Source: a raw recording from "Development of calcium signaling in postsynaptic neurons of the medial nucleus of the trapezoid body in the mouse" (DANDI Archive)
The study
The MNTB is an auditory brainstem relay of glycinergic neurons, each driven by a giant glutamatergic synapse, the calyx of Held. The authors image calcium in brainstem slices from mice aged one day to three weeks, spanning hearing onset (about day 12), while giving transmitter receptor agonists or trains of electrical stimuli.

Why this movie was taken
It is one of many recordings made to compare calcium signalling across ages; nobody chose it for what it shows, and it may be uneventful. Slice from a postnatal day 7 mouse (sex not recorded), electrical stimulation at 100 Hz; stimulus times are not stored. Widefield GCaMP fluorescence, brighter when calcium rises. Left: fluorescence at one fixed contrast, not corrected for bleaching. Right: dF/F against each pixel's running 40 s median after removing a linear trend, smoothed, black -2.9%, dark grey no change, white +8.6%; slow or sustained changes are suppressed. Every second raw frame (31-223 of 240), about 2 s apart, 0 to 192.4 s of clip time; pixels binned 4x4. No motion correction: paired light and dark edges suggest movement, and horizontal bands or uniform shifts may be optical. Scale not recorded; the picture may be rotated or mirrored.

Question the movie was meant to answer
Does fluorescence change in MNTB cells during a recording with 100 Hz stimulation at this age, and if so where, when and in how many cells?

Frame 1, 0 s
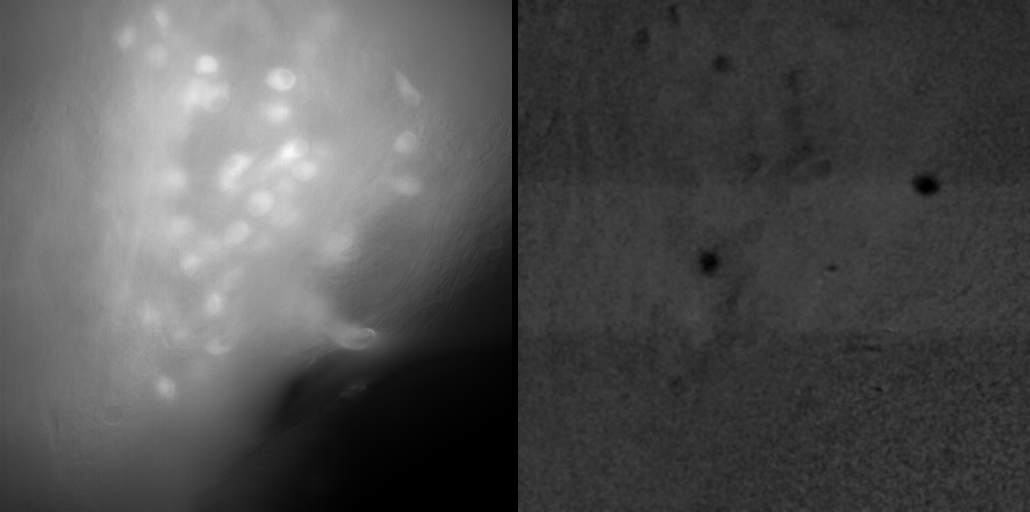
The principal neurons of the MNTB lie in this slice as roughly two to three dozen compact, GCaMP-bright somata. Some appear as rings, as expected when the indicator is kept out of the nucleus, and the haze around them probably comes from out-of-focus cells and neuropil. In this relay, each neuron normally receives one dominant calyx of Held, whose glutamate opens AMPA and NMDA receptors and drives spikes. Calcium then enters through voltage-gated channels and NMDA receptors, and pumps and exchangers clear it. At P7, calyces are generally in place but still maturing, before hearing onset. The slice has lost its cochlear drive, so the 100 Hz train tests how many neurons can be recruited and how well they handle the calcium load.

No soma is clearly above its local baseline now, so there is no sign of a population response. Two somata, one on each side of the main cell group, sit well below their running median, and several others dip faintly. The two are probably in a low-calcium phase within a window where they are mostly brighter, before a rise or after one; real inhibition is not needed to explain this. The broad horizontal bands cross cells and background alike, so they are probably optical.

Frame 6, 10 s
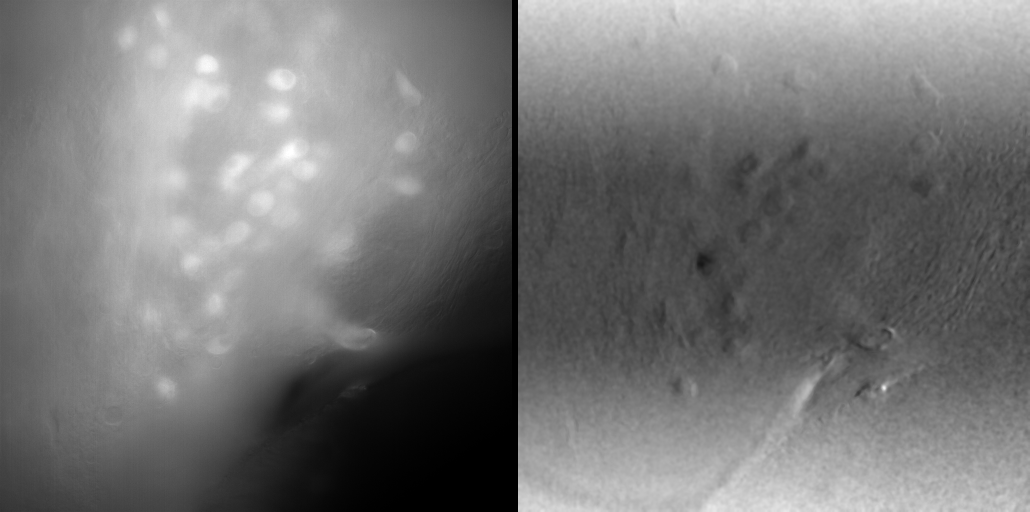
Two MNTB neurons are slowly gaining fluorescence, while the population shows no rise that would mark a response to the train. They are the two somata that began dark against their running medians. By 8 s the soma at the lateral edge of the group goes from about 11% to 12% brighter than its surroundings, and the other from just under 10% to nearly 11%. A darkness that lingers in dF/F therefore does not mean that calcium is still low and flat; it means that the window's median is brighter still. Both climb smoothly while the slice moves out and partly back, so sideways movement explains it poorly, although focus could contribute. Neighbouring somata do not climb with them, so a slow spontaneous calcium rise in each cell is likelier than a shared synaptic volley.

The slice itself has moved a little. From about 4 s, somata, fibres and the tissue margin carry paired dark and light edges, the light one on the side facing the margin, and the offset persists to 10 s. Fluid flow or tissue relaxation could cause this; the faint darkening of central somata may be the same shift or slight defocus. The late brightening also covers the tissue-free area, so it is optical rather than neuropil calcium.

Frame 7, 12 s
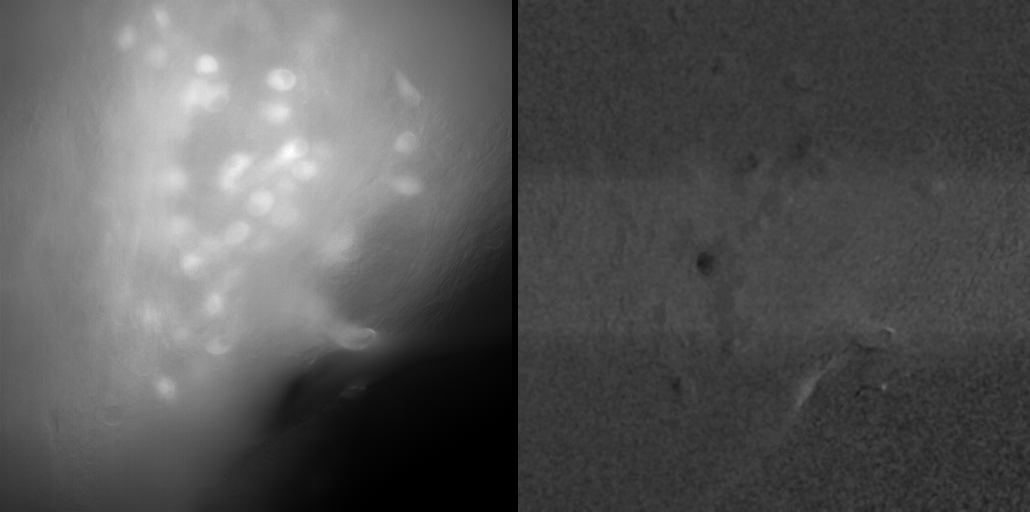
The MNTB neurons still show no shared calcium rise, so nothing yet looks like a response to the train. One neuron, the second of the two that began dark, remains clearly below its own median. With the broad bands largely flattened, it stands out as a dark, nearly whole cell body without a matching light edge. Movement alone would therefore explain it poorly, and this cell is probably at lower calcium than it will have for much of the surrounding window. It is already on its way up: in raw fluorescence it is now between 11 and 12% brighter than its surroundings, against just under 10% at the start, and the lateral soma has reached about 13%.

The faint darkening of the central somata has mostly faded along with the field-wide change, so much of it was probably optical or due to slice shift rather than a shared fall in calcium. The slice has not fully returned to its reference position: the tissue margin keeps a weaker light streak, and the soma nearest it still has a dark side paired with a faint light one.

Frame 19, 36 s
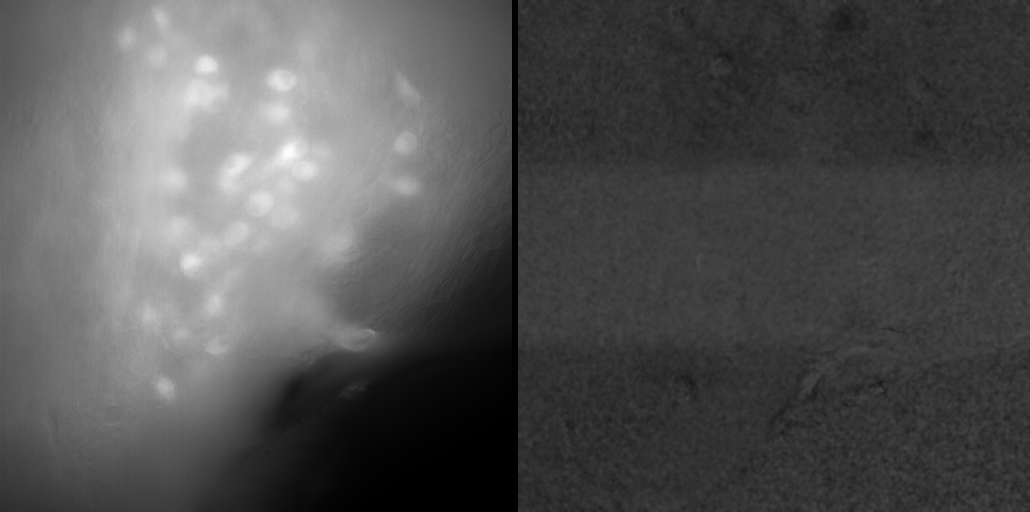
One MNTB neuron, the soma that stood dark through 12 s, keeps gaining fluorescence. It meets its own median by about 20 s, but the raw signal does not stop there: the cell goes from about 11.5% to 14.7% brighter than its surroundings by 36 s. Its total light rises as well as its sharpness, so a real calcium rise is likelier than focus alone. The lateral soma levels off near 13.5% at about 20 s. Most of their neighbours do not rise with them, so spontaneous firing or slow calcium handling in individual cells is a better guess than a shared volley from the train.

A blurred, probably deeper cell at the far end of the group from the tissue margin loses fluorescence. It falls below its median from 28 s, is a dark spot with no matching light edge at 32 s, and its raw excess over the surroundings shrinks from about 5.5% to under 2% between 22 and 36 s. The spot looks weaker by 36 s because the median is following it down, not because the cell recovers. Calcium decline or drift of the cell out of the focal depth could each explain this.

From 24 to 32 s the slice shifts again, with a dark edge where the margin was light, so roughly the opposite way; it has largely returned by 36 s. The brightening at 24–28 s includes tissue-free area, so it is optical.

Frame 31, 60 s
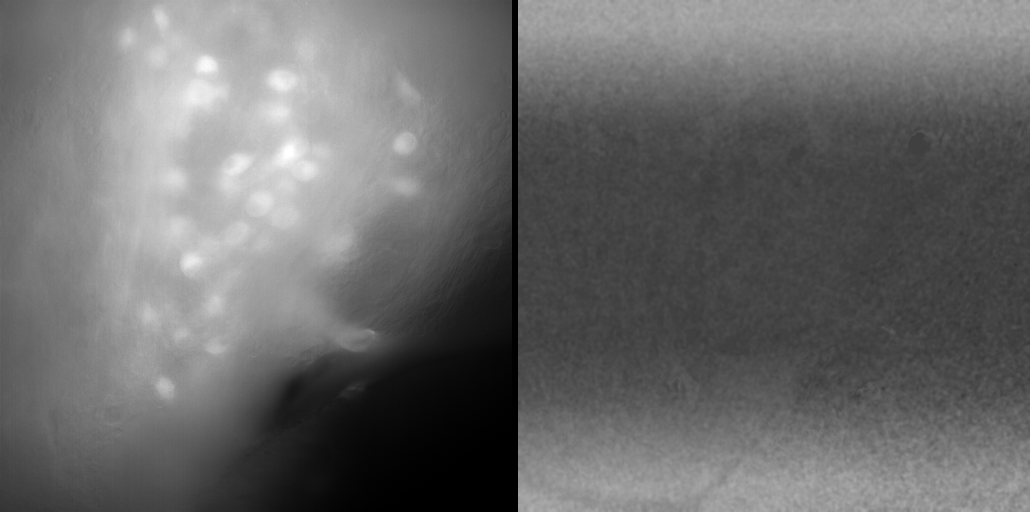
A third MNTB neuron starts a slow calcium rise of its own, while there is still no shared rise that would mark a volley from the train. It is an outlying ring-like soma on the margin side of the main group. Flat near 11–12% above its surroundings until about 40 s, it climbs to about 15.5% by 60 s in raw fluorescence and gains total light, not only sharpness. It looks dark in dF/F at 60 s because it is compared with a window that is mostly brighter still, so inhibition need not be invoked. The neuron that rose first levels off near 15% from about 44 s, so the cells do not rise together.

From 44 to 56 s several somata at the far end of the group darken slightly, but this coincides with paired edges at the tissue margin and disappears by 60 s. Slice movement or defocus explains it better than a joint calcium fall. The blurred far-end cell that dimmed from 22 s has not recovered: its dark spot vanishes from dF/F only because the median has followed it, and in raw fluorescence it is almost lost by 60 s. The bright bands at 40–44 and 60 s cross tissue-free area, so they are optical.

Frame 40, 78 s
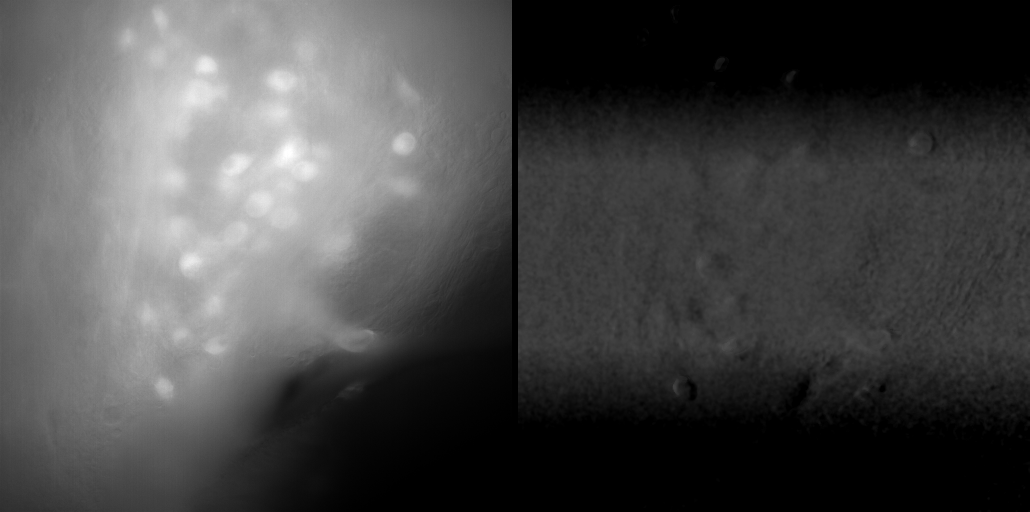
The outlying MNTB neuron completes its slow calcium rise while the population still shows no shared response. Its soma goes from about 15.5% to 18.4% brighter than its surroundings between 60 and 72 s, then holds. Counted from 40 s, it gains about 6–7 percentage points over half a minute. In dF/F it turns from dark to a nearly whole pale cell body by 72 s, and it keeps its ring-like shading, so the indicator does not obviously enter the nucleus. Total light increases with sharpness, so focus alone is unlikely. Such a slow rise in one cell suggests spontaneous activity, slow calcium handling or injury-related loading rather than a 100 Hz volley. A crescent-shaped soma a little way in from the tissue margin begins a similar climb, from about 9% to 10.5%.

Several far-end somata look briefly bright at 76 s, but the slice is shifting then: the isolated soma near the tissue margin has one light and one dark side, and the far-end cells are reduced to thin light crescents by 78 s. I would not count these as calcium rises. The deep dark bands at 78 s extend into tissue-free area, so they are optical and may hide weak signals at both ends.

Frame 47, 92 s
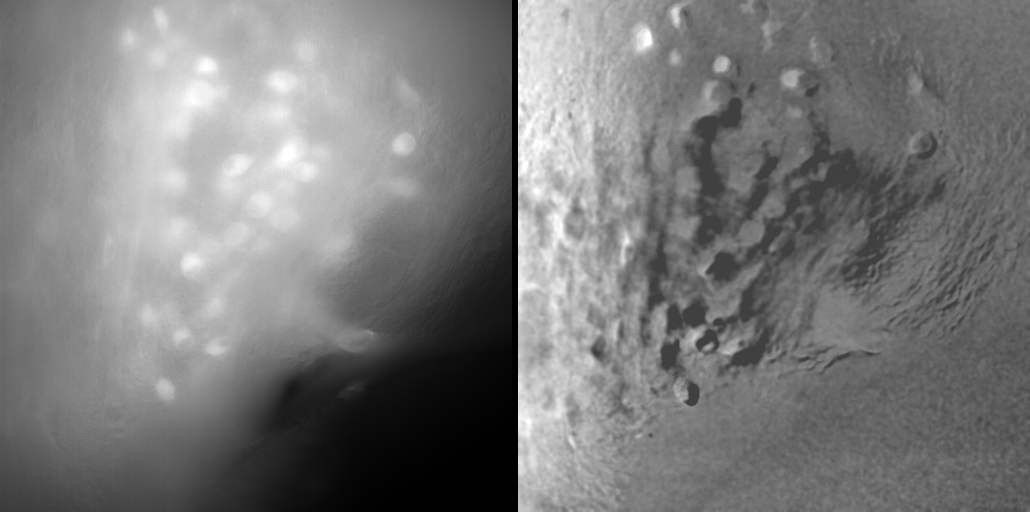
The tissue brightens abruptly between 90 and 92 s, the first event with the onset expected of a response to the 100 Hz train. Raw fluorescence is level through 90 s and then jumps within one sampling interval, by about 8% in the tissue flanking the group on the side away from the lateral soma and by 2–4% over the central and lateral somata. This smooth gradient argues against a lamp change, and the jump comes while the slice has moved only slightly, so movement is a poor cause. Other slices in the dataset stimulated at 100 Hz jump at the same point, about two minutes into acquisition, so the train is the probable trigger. The somata brighten by about as much as the tissue around them, so calcium entry into fibres, neuropil, glia or out-of-focus cells may dominate, and few neurons can be called individual responders. Tissue-free area lightens less, as scattered fluorescence would. The flat dark patches among the cells mark places whose brightness equals the running median, not calcium falls.

Before the jump, about four far-end somata look pale from 80 s, but they gain nothing over their surroundings in raw fluorescence, so their paleness comes from the moving baseline. The crescent-shaped soma near the margin does rise, slowly, to about 12% above its surroundings by 90 s.

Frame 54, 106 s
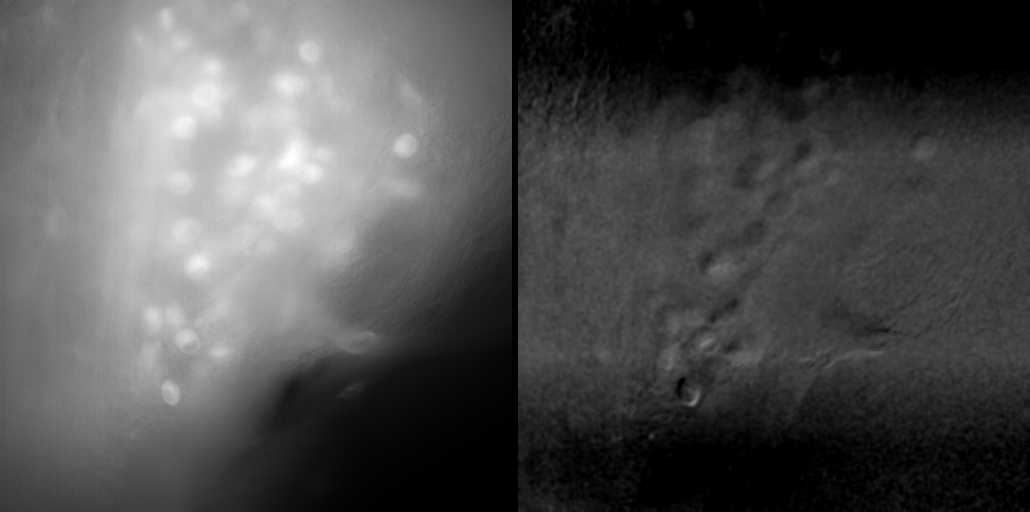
The response peaks and subsides while the slice is displaced. Fluorescence in the flanking tissue holds about 8% above its earlier level at 94 s, falls to about 5% by 98 s and to 3–4% by 100–102 s; over the central somata it peaks near 5% and settles near 3%. A fast rise and a decay over several seconds fit calcium entering during the train and then being cleared, mainly in a diffuse compartment. The remainder could be lingering calcium or the new view, and the running median hides it by adopting it as baseline.

Movement grows after the brightening: between 90 and 98 s the central and margin-side somata slide by roughly a fifth to a quarter of a cell diameter, and the lateral cells by less, so the tissue deforms rather than shifting as a block. Several somata come into sharper outline, including cells barely resolved before and one near the margin that now reads as a ring, while others at the far end soften, so there is a depth component. Activity-driven swelling of neurons and glia, to which optical signals in stimulated slices are generally attributed (PMC3585794), is one possible cause; a mechanical effect at the electrode is another. These focus changes make it impossible to read calcium from the paired edges on single somata. The dark bands at 106 s are optical.

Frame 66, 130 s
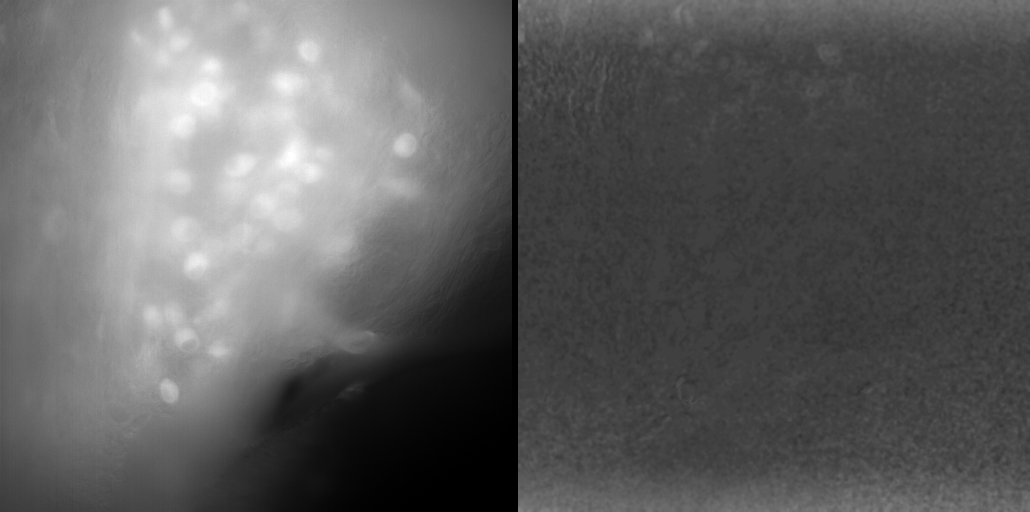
The MNTB neurons stay quiet after the event at 92 s: from 114 s the central somata blend into their surroundings in dF/F, with no cell brightening as a whole. A second strong 100 Hz volley would normally load calcium for long enough to be caught at this sampling, so probably no further train fell here. Quiet dF/F does not mean full recovery, because raw fluorescence is still about 3% above its level before 92 s, over cells and flanking tissue alike; lasting calcium or the new view could account for that.

The paired edges at 106–110 s fade by 114 s, yet the somata keep most of the outlines they took on after 92–96 s. The slice therefore stays near its new position while creeping slowly back, and the running median catches up with it. The tissue margin still wobbles slightly until about 126 s.

A few far-end somata look faintly pale at 110, 118 and 126–130 s. Some of them regain contrast gradually and sharpen as the slice creeps back, so returning focus explains them better than calcium; at 114 and 122 s dark bands hide these cells.

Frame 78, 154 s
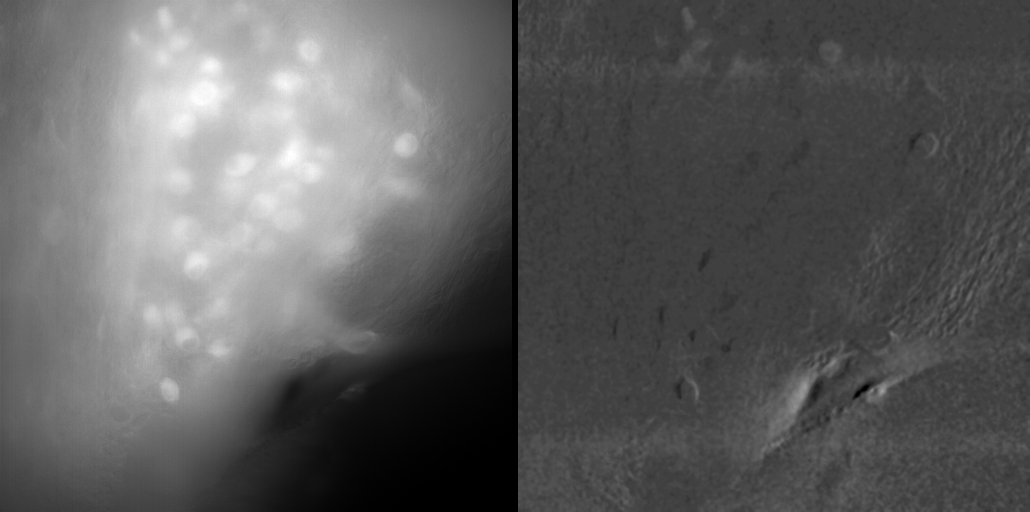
The MNTB neurons still show no shared calcium rise; the slice itself moves again. After a small displacement at 134 s that mostly relaxes by 138–146 s, the tissue margin shifts the opposite way at 150 s and further at 154 s. The lateral soma and the soma nearest the margin then carry a dark side facing the cell group and a light side facing outward, and the flanking fibrous tissue breaks into light and dark streaks. Tissue sliding outward, perhaps from fluid flow or relaxation, explains this better than calcium entry into fibres. The small dark slits on several central somata fit the same shift, not calcium falls.

One round far-end cell is faintly pale at 142 and 146 s and again, as a nearly whole body, at 154 s; a dark optical band hides it at 150 s. In raw fluorescence, however, it loses contrast over this interval, from about 9.5% to 8.5% above its surroundings, and its outline softens. It came into view only as the slice deformed after 92 s, so it is probably drifting out of focus, and its paleness in dF/F is not good evidence of a calcium rise.

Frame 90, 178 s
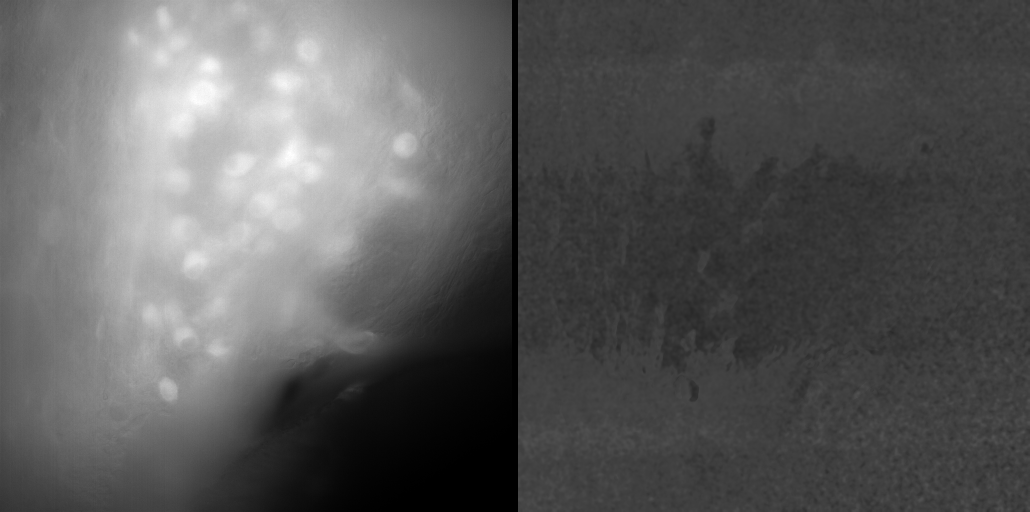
The MNTB neurons still show no shared calcium rise; the main event is the slice sliding back. The outward displacement holds through 162 s, then the streaks in the flanking fibres and at the tissue margin fade by 170 s. The soma nearest the margin carries a dark outer side by 178 s where it had been light, and the dark slits on several central somata turn faintly pale at 170–174 s. These sign reversals in the same places fit return movement, with the running median lagging, better than calcium entering those cells.

The round far-end soma is pale at 158 s and again at 170–174 s, but it and its neighbours lose that brightness under the dark band at 166 s and nearly merge with their surroundings by 178 s. They brighten and darken with the optical bands, and the round soma keeps losing raw contrast and sharpness, so calcium is a poor explanation.

The mild central darkening at 178 s spans cells and the tissue between them, so it is probably optical rather than a collective calcium fall.

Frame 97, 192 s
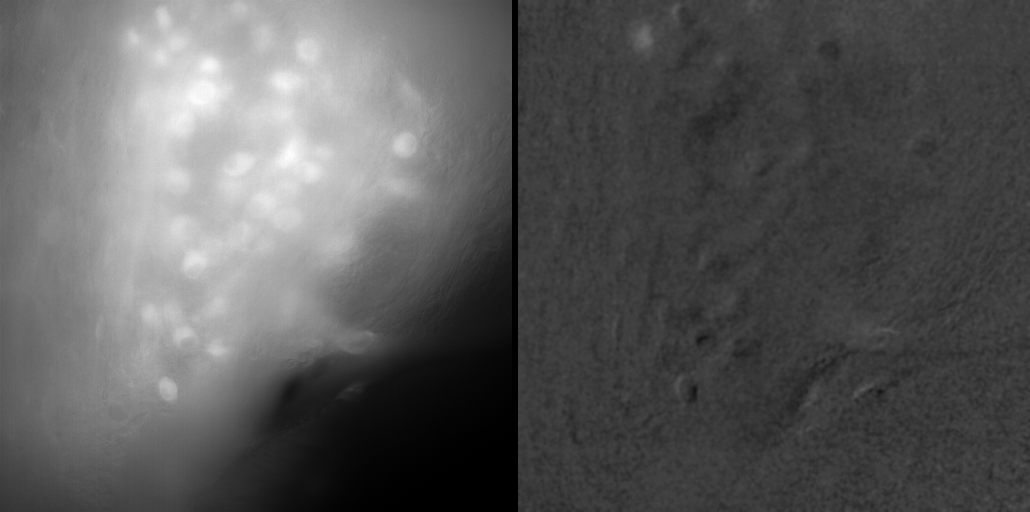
One MNTB neuron at the far end of the group, beside the flanking fibres, stands out as the slice settles, while the population still shows no shared response. Its soma is barely visible in dF/F at 182 s, stays pale through the dark bands at 182 and 190 s, and by 192 s is a nearly whole bright body with no matching dark edge. In raw fluorescence this is the end of a much longer recovery: the cell lost most of its contrast when the slice deformed at 92–96 s, and has regained it since, from about 2% above its surroundings at 100 s to 6.4% at 182 s and 7.3% at 192 s, sharpening as it does so. It is still below the 9–10% it had before the deformation. A neighbour recovers likewise, while the round far-end soma, which appeared only after the deformation, fades. Such opposite changes fit a depth shift being undone better than calcium, although the slight late acceleration leaves a small calcium rise possible.

The slice moves again by 192 s, putting paired edges on the margin and nearest soma. Overall, the clip's one abrupt, widespread rise is at 92–94 s; the clearest single-cell rises are the slow ones before it.

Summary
Each MNTB neuron is normally driven by one calyx of Held. Glutamate release makes it spike, calcium enters through voltage-gated channels and NMDA receptors, and pumps and exchangers then lower it. At P7, before hearing onset, a 100 Hz train tests that coupling.

Before 90 s, four neurons brightened slowly and at different times. Two rose from the start, one until about 20 s and the other until about 44 s; an outlying soma rose from about 40 to 74 s, and a crescent-shaped soma near the margin from about 50 to 90 s. Each gained roughly 2.5 to 7 percentage points over its surroundings. A blurred far-end cell dimmed from 22 s and did not recover.

Between 90 and 92 s the whole tissue brightened abruptly, by about 8% in the flanking tissue and 2–4% over most central and lateral cells. It peaked by about 94 s and largely subsided by 100–102 s, leaving roughly 3%. The slice deformed over 92–98 s and then crept back, changing which somata were in focus. No comparable event followed.

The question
Yes, fluorescence changes, and one change is probably evoked: the field-wide rise at 92–94 s. Its onset is abrupt, it is graded across the tissue, and it precedes most of the movement. Other slices stimulated at 100 Hz jump at the same point in acquisition. Stimulus times are not stored, so the link is an inference, and a light-scattering contribution is possible.

The number of responding MNTB cells cannot be given. The somata brightened by about as much as the tissue around them, so their own calcium cannot be separated from fibres, neuropil, glia and out-of-focus light. The four slow single-cell rises began before the event and are not responses to it. The paleness of far-end somata at 80–90 s comes from the moving baseline, and that of the far-end soma at 182–192 s probably from returning focus.

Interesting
1. The flanking tissue brightened at least twice as much as most somata. Stimulated fibres, neuropil or glia may carry more of the signal than the neurons at this age, or the electrode may lie on that side. Confidence is moderate that the rise was evoked and low for its source. Repeat with logged stimuli and optical sectioning, using GCaMP restricted to neurons or to glia, then block glutamate receptors and, separately, sodium channels.

2. Four neurons rose one after another over tens of seconds, without the train. Spontaneous activity, store release or injury could cause this; in neonatal cortical slices, injured neurons accumulate calcium and can fill their nuclei with GCaMP (PMC11232372), though the outlying soma here kept its ring-like shading. Confidence is moderate that these are calcium changes, since total light rose too, and low for the cause. Image unstimulated slices with a calcium-insensitive red reference and a death marker, with and without tetrodotoxin.

3. The slice deformed just after the rise, unevenly and with a slow return. Swelling of active neurons and glia could move tissue, as could the electrode. Confidence is low. Measure displacement against stimulus strength, with glutamate receptors blocked.

